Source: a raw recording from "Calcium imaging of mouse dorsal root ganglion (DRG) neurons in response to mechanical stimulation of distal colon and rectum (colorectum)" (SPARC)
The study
The authors keep mouse DRGs connected to the colorectum ex vivo, stimulate the gut mechanically and chemically, and image which sensory neurons respond and where they lie.

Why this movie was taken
It is one of many recordings made to survey colorectal afferents across spinal levels; nobody chose it for what it shows. It films an L5 DRG (mouse 20200923, saline group) in widefield; VGLUT2 neurons express the calcium sensor GCaMP6f (brighter when calcium rises). The file name indicates graded colorectal distension, 15 to 60 mmHg; onset times are not recorded. Only a small share of a ganglion's neurons serve the colon. Left: fluorescence as deposited, reduced in size. Right: the same field, aligned, showing each spot's rise over baseline relative to its surroundings (black none, white 7%), lightly smoothed in space and time. It hides field-wide changes; focus shifts, movement or debris can light it up, and rings or crescents are probably dust. One frame in 7 of 1225 was kept (175 frames), so brief events can be missed. No time stamps (complete recordings in this series last about 30 to 35 s); scale unknown.

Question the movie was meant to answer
Do any neurons in this ganglion change their calcium signal during colorectal distension, and if so, which and when?

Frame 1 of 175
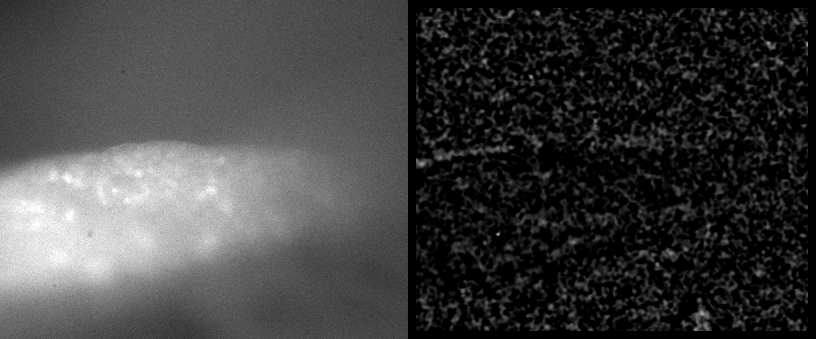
The L5 ganglion holds the cell bodies of sensory neurons whose axons run out to the periphery and centrally toward the spinal cord, and a small minority of them may reach the colorectum. Distension should stretch their endings in the gut wall; mechanically gated channels depolarise the endings, and spikes travel along the axon. When spikes invade the soma, voltage-gated calcium channels open, and GCaMP6f reports the calcium that enters. VGLUT2 marks most DRG neurons, so the sensor is not limited to gut afferents, and a response has to be picked out by its timing. Known colorectal afferents differ in threshold, some firing at low pressures and others mainly at noxious ones, which the 15 to 60 mmHg steps are meant to separate.

At present the neurons appear to be at rest. Clustered somata glow near the ganglion's exposed margin, while deeper ones blur together in widefield. Their steady brightness probably reflects sensor level, resting calcium and focus, so a bright cell is not necessarily an active one. No soma-sized rise stands out from noise in the change map; the faint streak follows the ganglion's edge, as slight tissue movement would produce. Whether distension has begun cannot be told.

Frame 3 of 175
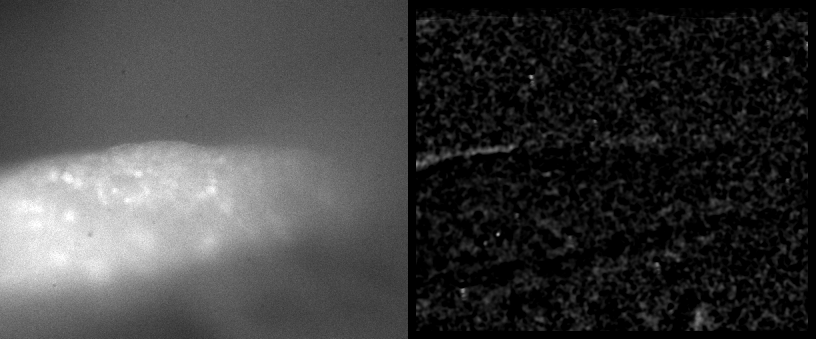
The ganglion's neurons still appear to be at rest: the clustered somata near the margin keep their brightness, and none shows a soma-sized rise above background. If recordings in this series last 30 to 35 s, this interval covers only about 0.4 s. That is still long enough for GCaMP6f to begin reporting a spike burst, so no strong burst seems to have reached the visible cell bodies, although a few spikes or a deep, blurred cell could be missed.

The ganglion also holds still: neither its somata nor the dust beyond it changes position. The continuous line along the margin therefore probably marks a small mismatch between this resting position and the map's baseline, not tissue being pulled now. Small paired spots beyond the tissue, where there are no somata, are dust. With no movement and no response, nothing suggests that distension has begun.

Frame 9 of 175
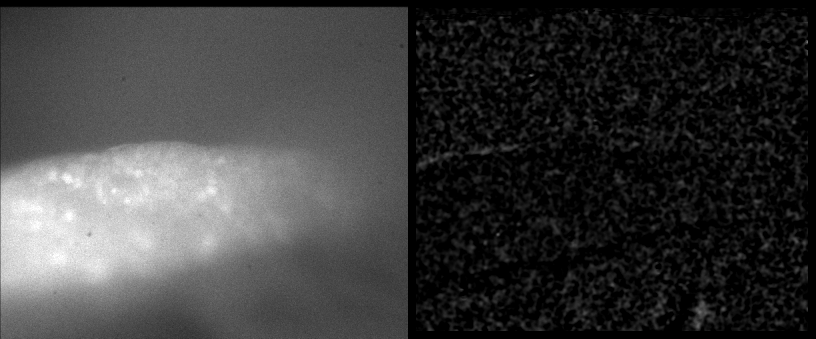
The neurons still show no calcium response, but the ganglion itself has moved, and this is probably the start of the first distension step. Somata near the margin keep their pattern and brightness, and none develops a lasting rise in the change map. At the series' usual recording length this interval covers about 1 s, enough for GCaMP6f to reveal a sustained burst in a well-focused cell.

The movement comes late and fast, within the last two kept frames, and carries the tissue most of a small soma's width relative to the dust. The deposited movie has been aligned to follow the displaced tissue, which is why a blank strip opens at its edge. The margin line fades at the same time.

Three other distension recordings of this study begin to shift at the same point in the recording, so a timed stimulus is likelier than drift or bath flow. In this group's published protocol the colorectum is distended by computer-controlled valves in 5 s steps of 15, 30, 45 and 60 mmHg (PMC6513768), which would make this one nominally 15 mmHg. A filling gut could pull the ganglion through its attached nerve, but that route is not seen.

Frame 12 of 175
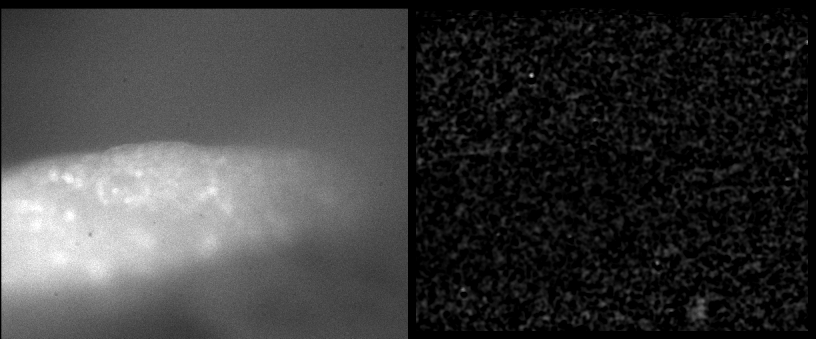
The neurons remain silent while the ganglion reaches its displaced position and holds it. None of the somata near the margin, nor the blurred ones below, gains a lasting rise in the change map, and their pattern in the fluorescence is unchanged. At the series' usual recording length this adds about half a second, so any gut afferents in focus are probably not yet firing a sustained burst at what is probably the first, lowest pressure.

The shift is complete by the first frame of this interval, after which the tissue stays put. A quick move to a new level, followed by a hold, fits a pressure step better than drift. The one point that strengthens lies beyond the tissue and has a dark partner. It is dust displaced by the jump, and it grows because the map is smoothed in time, not because the tissue keeps sliding. A diffuse patch well below the ganglion's bright body was already present and has no soma outline; it may be out-of-focus tissue or debris.

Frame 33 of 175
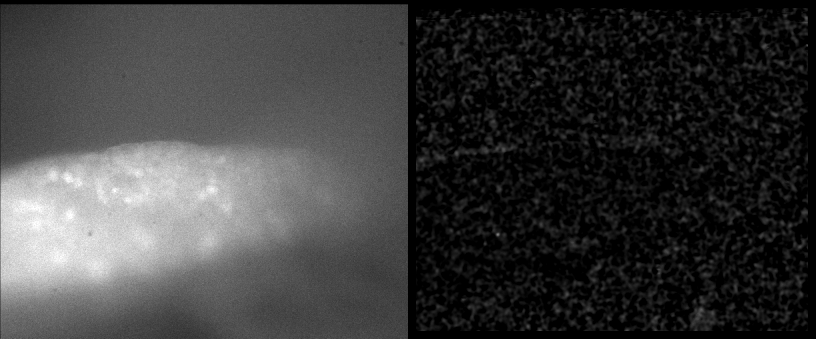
The neurons stay quiet for roughly another 4 s (at the series' usual recording length) while the ganglion holds its displaced position, so no well-focused cell responds to what is probably the first distension step. The somata near the margin keep their pattern and brightness, and that time is long enough for a slowly adapting afferent to build a clear GCaMP6f signal. Few responders are expected here: in a survey of 791 lumbosacral colorectal afferents with this preparation, 91% lay in L6, 8% in S1 and only seven cells in L5. All seven were high-threshold, responding at 30 mmHg and above (PMC6513768).

The ganglion then moves part of the way back in the newest kept frame. It has been displaced for about 24 kept frames, close to 5 s, which matches one published pressure step. The margin line returns and the point beyond the tissue disappears.

A new point inside the ganglion coincides with a dark speck. The speck travels with the tissue, so it is a mark on the ganglion, not dust on the optics. It becomes less sharp as the tissue returns, which lights up the map. The pull therefore changes focus as well as position, and no soma is firing at this point.

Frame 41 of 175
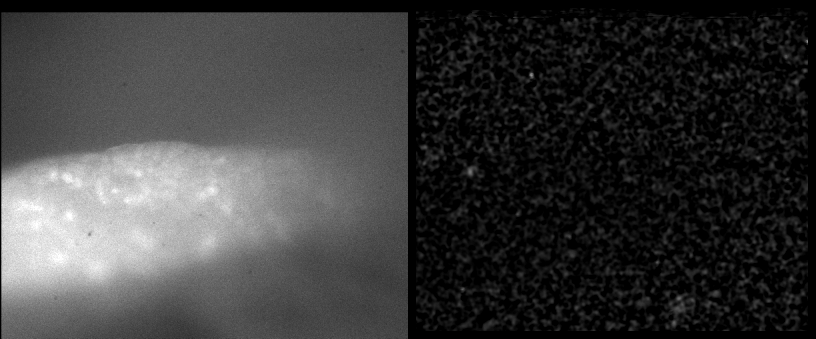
The ganglion shifts again, probably because a second distension step begins, and no neuron shows a rise that can be told from that movement. Until the last two kept frames every visible soma stays quiet while the tissue rests near its starting position. The new shift begins about 32 kept frames after the first and carries the tissue about one and a half times as far, as the next pressure, nominally 30 mmHg, might.

In those two frames a compact, roughly soma-sized rise appears at the edge of the bright cluster nearest the margin. The fluorescence just below it falls slightly at the same moment, a loss the map cannot show, so the bright cluster has probably shifted or refocused slightly. Firing is less likely: GCaMP6f should rise across a whole cell and outlast the jump.

The interior point by the dark speck disappears as that speck, fixed to the tissue, sharpens again. The diffuse patch below changes position with the shift, so it is probably not a cell. The margin line strengthens, then vanishes.

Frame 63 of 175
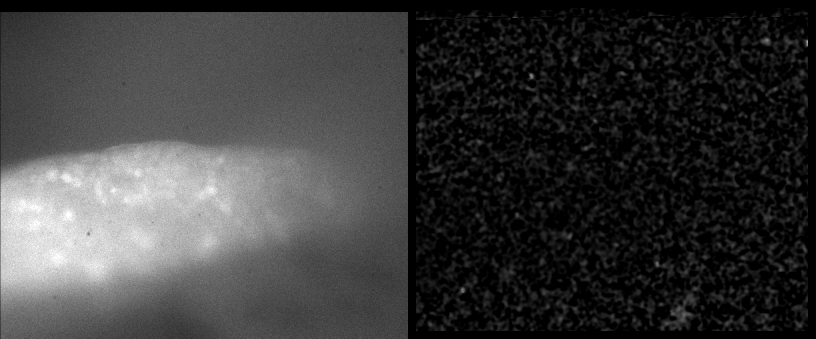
No neuron shows a convincing calcium rise while the ganglion is held in its second displaced position, probably through most of a second distension step. The spot beside the bright somata near the margin is gone within a second of the shift (at the series' usual recording length) and does not return over the following 4 s or so, so it now looks like a movement effect. A brief burst followed by fast calcium clearance cannot be fully excluded, but sustained firing by that neuron is unlikely.

The ganglion stays almost still, and its somata keep their pattern and brightness. This makes the silence informative: a slowly adapting afferent in focus should show up if it were firing strongly. If this step is 30 mmHg, it is already in the range treated as noxious in mice, where high-threshold colorectal afferents can begin to respond (PMC6513768). Responders may lie out of focus or out of view, or this ganglion may have none.

The persistent small points lie outside the main soma-bearing tissue and probably mark displaced dust. The diffuse patch below the ganglion fluctuates without a soma outline.

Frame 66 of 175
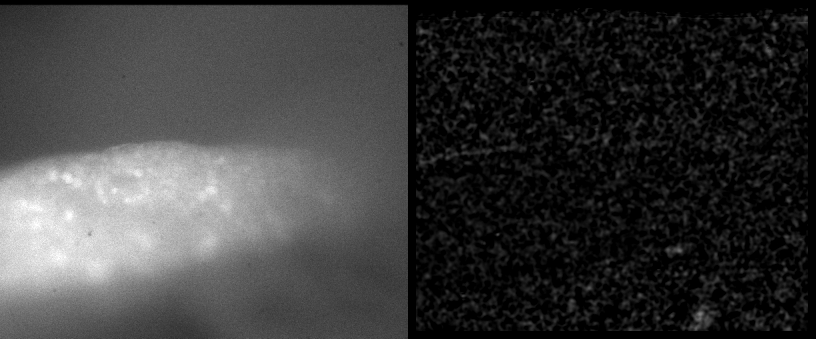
The ganglion moves back as the second distension step probably ends, and its neurons still show no convincing calcium response. Between the second and third of these four kept frames, well under a second at the series' usual recording length, the blank strip narrows and the margin line returns. The dust points beyond the tissue fade at the same step. The tissue had been displaced for about 24 kept frames, nearly the same time as in the first episode, which fits a timed stimulus better than spontaneous gut contraction or bath flow. The somata near the margin keep their pattern and show no rise.

A faint, flattened patch appears with the return and persists into the newest frame. It lies along the blurred lower border of the ganglion's tapering end, where no soma is resolved. A steep brightness edge or out-of-focus material displaced there would produce it; a deep neuron that fires when tension is released is less likely, but would keep brightening once the tissue settles. The diffuse patch farther below moves again with the shift, further evidence that it is not a cell.

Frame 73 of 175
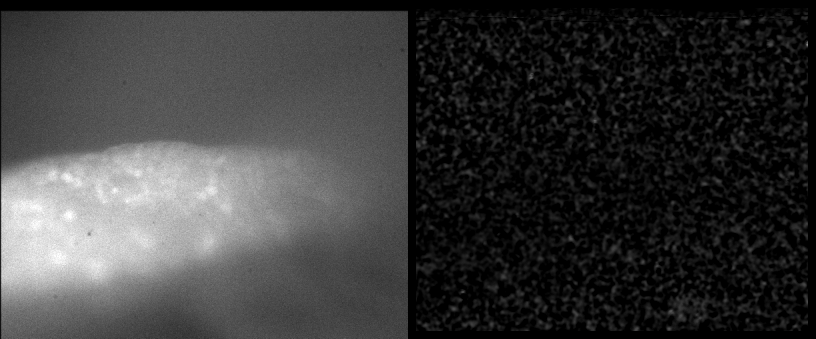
The neurons remain without a convincing calcium response over another 1.3 s or so (at the series' usual recording length), and the ganglion is pulled away again in the newest frame, probably by a third distension step. This shift starts about 32 to 33 kept frames after the second, the same spacing as between the first two. So regular a rhythm fits a valve-controlled protocol much better than bath flow or random stage movement. The margin line weakens, then disappears as the blank strip widens, and the diffuse patch below spreads and dims at the same step.

The flattened patch on the blurred lower border shrinks to a small point, then is gone in the newest frame. A deep neuron that had begun sustained firing should have kept gaining signal, so displaced, out-of-focus tissue now explains the patch better.

A faint spot beside bright somata toward the ganglion's tapering end appears briefly and is gone within about half a second, barely above the flicker. A few spikes could do this, but so could a bright soma moving slightly.

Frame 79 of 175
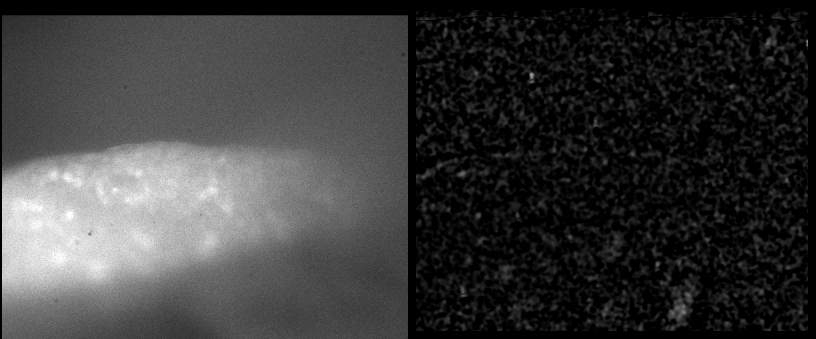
Several deeper cell bodies show a faint rise, but it arrives with the third displacement of the ganglion and is too synchronous to read as afferent firing. In the first kept frame after the previous one, the tissue moves to its farthest position so far, probably under the third pressure step, nominally 45 mmHg. Weak, soma-sized patches appear over blurred bright somata along its lower part as it does so, then stay level for about 1 s (at the series' usual recording length). Measured against their surroundings, the two clearest of these deep cells rise by little more than 1% in the second episode and nearly 2% now, roughly in proportion to the displacement.

Distension could recruit several afferents, but different thresholds and conduction delays would tend to stagger them, and sustained firing should build the GCaMP6f signal. The non-cellular patch below the ganglion sharpens at the same step, and the dark speck fixed to the tissue is sharper when the tissue is displaced, so refocusing is more likely. A few deep cells responding by coincidence cannot be excluded; a rise that outlasts the tissue's return would support that.

The margin line also returns, so it probably marks imperfect alignment. Bright somata near the margin gain on one side and lose on the other, again without a convincing response.

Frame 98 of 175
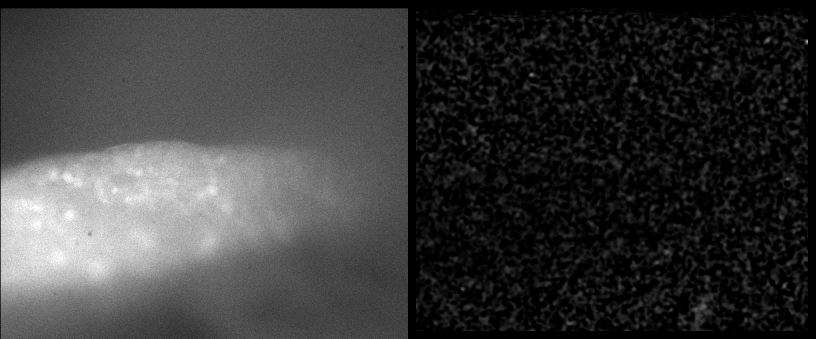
The deeper cell bodies were probably not firing: their faint rises end together when the ganglion moves back. For about 3 s (at the series' usual recording length), the weak patches over the lower, blurred somata hover near the same level without building. In the newest kept frame they vanish as the blank strip narrows by half. The margin line disappears, the dust point beyond the tissue fades and the non-cellular patch below dims and moves at the same step. Afferents that had fired for seconds would be expected to lose their GCaMP6f signal at differing rates as calcium is cleared. In an S1 ganglion of the same study, a soma that clearly responds to distension takes about 2 to 3 s to fade. The rise therefore fails the test I set earlier.

The displacement again lasted about 25 kept frames, so this return probably marks the end of the third pressure step. A spot beside bright somata near the margin also strengthens briefly, then gives way to a streak parallel to the edge, again fitting displacement. No well-focused neuron shows a convincing response to this step.

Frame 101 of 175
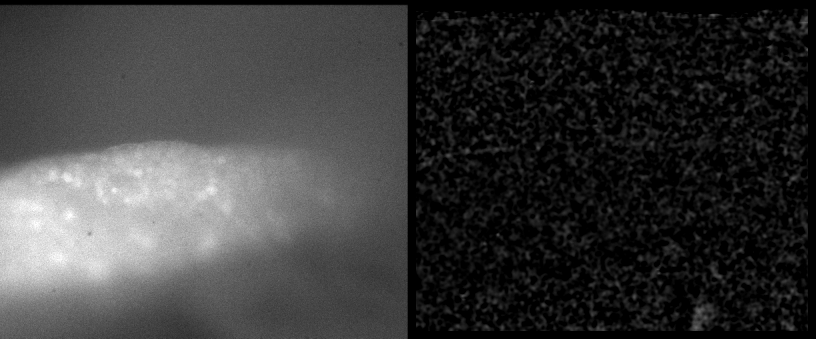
The neurons stay silent while the ganglion finishes moving back. Over roughly half a second (at the series' usual recording length), the blank strip narrows further and the dust point beyond the tissue disappears. The deeper somata that had seemed to rise do not light up again, and those near the margin keep their pattern, so there is still no sign of sustained afferent firing.

A small patch brightens on the blurred lower border of the tapering end, then fades within about two kept frames. It lies about where the flattened patch appeared during an earlier shift in this direction. A deep neuron firing twice in step with the movement is conceivable, but out-of-focus tissue displaced at that border is the simpler explanation. The margin line returns faintly, and the non-cellular patch below changes shape as well. If gut filling is pulling on the nerve, it has not produced a detectable response in these cell bodies.

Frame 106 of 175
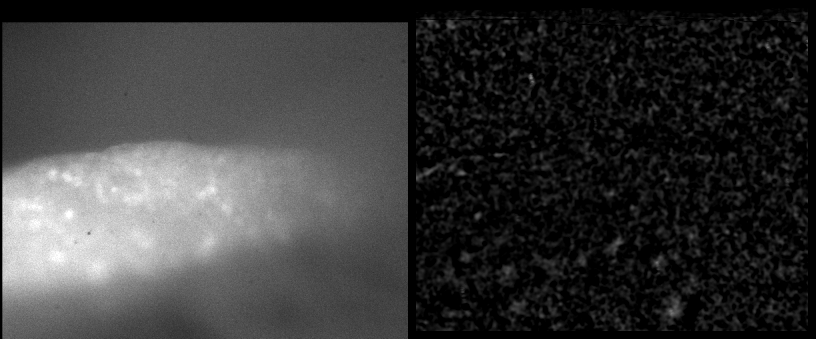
The deeper cell bodies show their faint rise again, and again it comes on in step with a jump of the ganglion, so movement explains it better than afferent firing. For most of this interval, about 1 s at the series' usual recording length, the somata stay quiet and the tissue holds its rest position. In the newest frame the blank strip suddenly widens further than ever, about twice a small soma's width. Weak patches appear together over several blurred lower somata and on the border below them. The non-cellular patch farther down sharpens and shifts at the same step, and streaks return along the margin.

This is the fourth jump. It comes about 32 to 33 kept frames after the third, and each jump has been larger than the last, as steps of 15, 30, 45 and 60 mmHg might produce. It is therefore probably the start of the highest pressure, when high-threshold afferents are most likely to fire. In an S1 ganglion of the same study a soma brightens by more than 15% within a few frames of this same step. Here the rises are far smaller, and the non-cellular patch changes as well, which favours displacement or refocusing. Only a cell that keeps brightening, or stays bright after the tissue returns, would argue otherwise. The sharper somata near the margin show no convincing response.

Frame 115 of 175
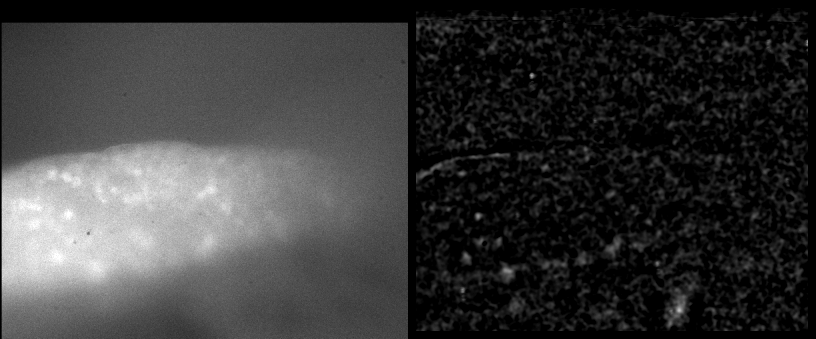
The deeper cell bodies keep their faint rise while the ganglion is held at its farthest displacement, which still fits a shift or refocusing better than firing. Over about 1.6 s (at the series' usual recording length), the blurred somata along the lower border stand out most. In the fluorescence their local rise of about 2 to 3% is nearly complete within a kept frame or two of the jump, then stays level instead of building as sustained spiking would be expected to make it. A steadily firing afferent could also reach a plateau, so these cells are worth following. However, they rise in proportion to the displacement, as they did at the smaller ones. The non-cellular patch below brightens on one side and darkens on the other, and some bright somata near the margin do the same, as displaced or refocused structures would.

The blank strip hardly changes, so the tissue is being held away from its earlier position, probably by what should be the 60 mmHg step. Tension passed along the nerve is a likely route, but the frames do not show it. If a lower soma stays bright when the tissue returns, the case for a calcium response would be stronger.

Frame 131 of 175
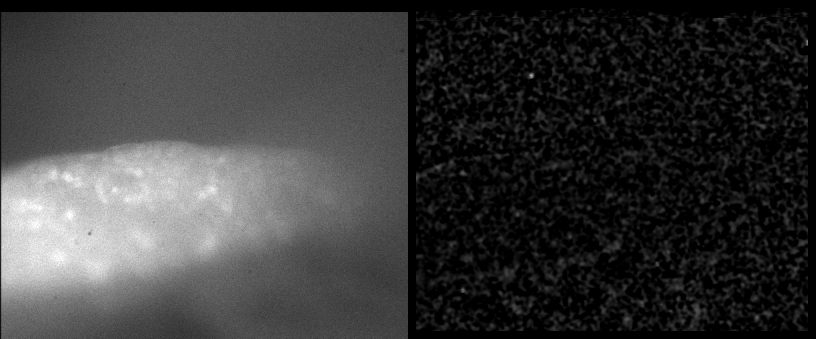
The lower somata I was following fail their test, so they were probably not firing. For about 2.8 s (at the series' usual recording length) they and the other deeper cell bodies hold their faint rises without building, while the ganglion stays displaced. A smaller bright soma above them also stays level within its noise. In the newest kept frame the blank strip narrows by nearly half, and these rises are lost together or sink into the flicker. The margin line nearly disappears and the non-cellular patch below fades too.

The tissue has been held for about 25 kept frames, so this is probably the end of the fourth and highest pressure step. Afferents could stop together when pressure is released, but the cell bodies should then clear calcium over seconds and at differing rates, as the S1 responder does, and the non-cellular patch would not follow. This second loss in step with the tissue's return strengthens the movement or refocusing explanation. No well-focused soma has responded convincingly to any of the four displacements, although a small, steady response that exactly followed the movement would be hidden by it.

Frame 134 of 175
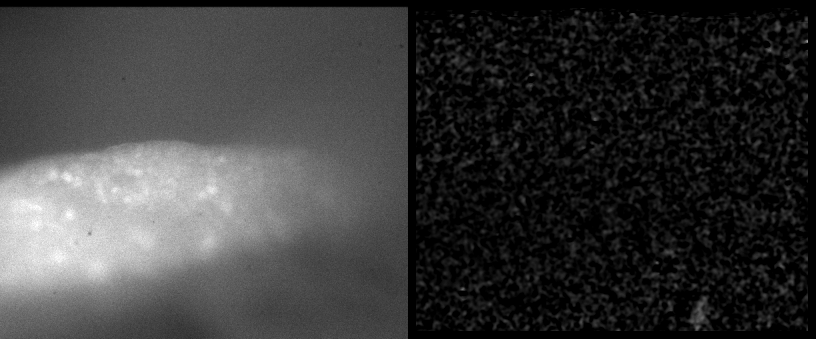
The neurons stay silent while the ganglion continues its return from what was probably the last pressure step. Over roughly half a second (at the series' usual recording length) the blank strip narrows again, mostly in the first step, and the margin line and the dust point beyond the tissue fade. The deeper somata that lost their faint rise do not regain it, and those near the margin keep their pattern, so there is no sign of firing when the gut is released.

A small patch brightens on the blurred lower border of the tapering end, then fades within about two kept frames. Similar patches appeared along this border during earlier returns. A deep afferent firing whenever tension is released is conceivable, but repeated displacement of out-of-focus tissue is simpler.

The non-cellular patch below strengthens and then holds, although it dimmed in the previous step of this same return. Its brightness therefore does not follow one direction of movement, and it probably reflects position and focus together.

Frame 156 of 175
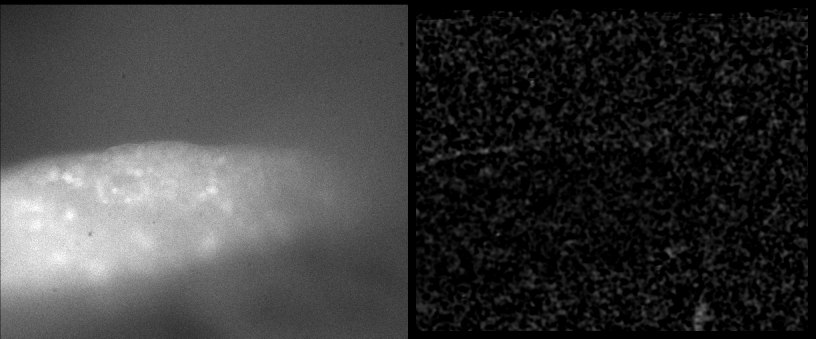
The neurons stay quiet for about another 4 s (at the series' usual recording length), and the ganglion creeps slightly further in its return direction before settling. The somata near the margin keep their pattern and brightness, and the deeper ones do not regain their faint rise. This stretch probably follows the last pressure step, so it tests for firing that outlasts or follows distension, not for the distension response itself. With the tissue steadier, a well-focused afferent with a strong after-discharge should have stood out.

The margin line returns about a second in and persists as the blank strip narrows a little, which fits slow residual displacement, perhaps a gut or nerve recovering slowly from stretch. A weak patch on the blurred lower border of the tapering end appears, is lost and reappears in the newest frame, in about the same place as before. A deep neuron firing in brief bursts cannot be excluded, but a barely visible signal at a steep brightness edge is more likely displacement. The non-cellular patch below persists.

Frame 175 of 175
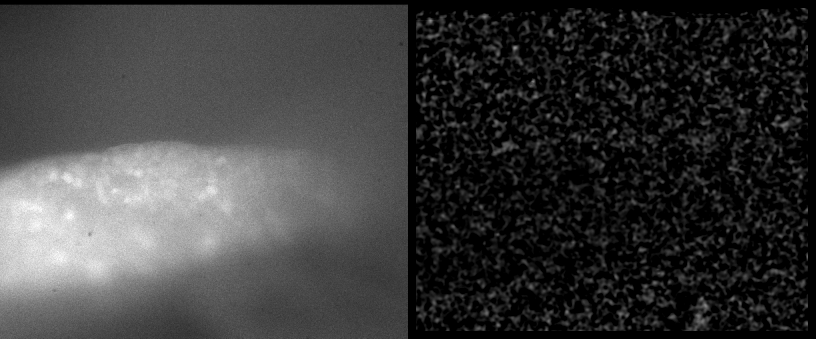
The neurons end the recording without a convincing calcium response. For about the last 3.5 s (at the series' usual recording length), somata near the margin keep their pattern, the deeper ones do not regain their faint rise, and the ganglion holds its position slightly short of where it began. The weak patch on the lower border only flickers, unlike sustained firing. In the last frame the margin line breaks into a short patch while flicker strengthens everywhere, including beyond the tissue. This is probably reduced time-smoothing at the movie's end, not neurons activating together.

Across the movie, four evenly spaced displacements of growing size probably mark the four pressure steps, and the only grouped rises came and went with them, so no colorectal responder can be named here. A local rise of about 4% lasting a few seconds should have shown in a well-focused soma. That does not show that L5 lacks responders: they may lie deep or out of view, and weak, brief or exactly movement-locked signals could be missed. With only seven of 791 colorectal afferents found in L5 in the published survey (PMC6513768), silence here is the likeliest outcome.

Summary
L5 DRG neurons carry signals from peripheral endings toward the spinal cord. Gut distension should stretch colorectal endings, and spikes reaching the soma should open calcium channels and brighten GCaMP6f. Times here take each pressure step as 5 s (PMC6513768), which makes the recording about 35 s.

The ganglion itself reports the stimulus. It is displaced four times, each time farther, in the proportion 8, 12, 15 and 22. Onsets fall at frames 8, 40, 73 and 106 (about 1.5, 8, 14.5 and 21 s), each hold lasts about 24 to 25 frames, and the returns come at frames 33, 65, 98 and 131. These are probably the 15, 30, 45 and 60 mmHg steps: three other distension recordings of the study show the same sequence, and two shear-flow recordings do not.

The somata keep their pattern throughout. A spot near the margin at frame 41 comes with a small loss beside it and does not last. Several deeper somata rise faintly in the third and fourth steps, stay level, and lose the rise as the tissue returns. A non-cellular patch changes with them, so movement and refocusing are the likeliest cause. The ganglion settles close to its starting position, and its neurons end without a convincing response (frame 175).

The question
No neuron in view shows a calcium rise that can be separated from tissue movement, so I can name no colorectal responder, although the probable time of each pressure step can be read from the displacement. The best candidates, the deeper somata at frames 74 to 97 and 106 to 130, rise by 1 to 3%, in proportion to displacement and within a kept frame or two of it. In an S1 ganglion of the same study, a true responder brightens by more than 15% at the fourth step and takes 2 to 3 s to fade. A transient local rise of about 4% should have shown here in well-focused somata. Weak, very brief or deep responses, or a steady one that exactly follows the movement, cannot be excluded. There is no pressure trace, so the pressures are inferred.

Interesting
1. The ganglion's displacement grows with each step (frames 20, 50, 85, 115). Filling of the gut probably pulls it through the nerve, but the pressure line moving the chamber could do the same. My confidence that the steps are the distension is high; for the nerve as the route it is moderate. Record pressure with the images, then repeat with the nerve slackened, or pressurise the line with the gut disconnected.

2. The deeper somata brighten in proportion to the displacement (frames 79 and 115). Refocusing is likely: a dark speck fixed to the tissue is sharper when displaced, and some somata brighten on one side while dimming on the other. Stretch could also admit calcium directly, since indenting the soma of cultured DRG neurons opens mechanically gated channels in a graded way (PMC2922334). My confidence in that is very low. Add a calcium-insensitive fluorophore and image in several planes; a true rise should change only GCaMP6f.

3. No neuron responds even at the probable 60 mmHg step. The published survey found only 7 of 791 colorectal afferents in L5, all high-threshold (PMC6513768), so this field may simply hold none; poor sensitivity in this preparation is the alternative. Confidence in the first is moderate. Stimulate the nerve electrically to show that these cells can respond, and image L6 of the same mouse during the same steps.

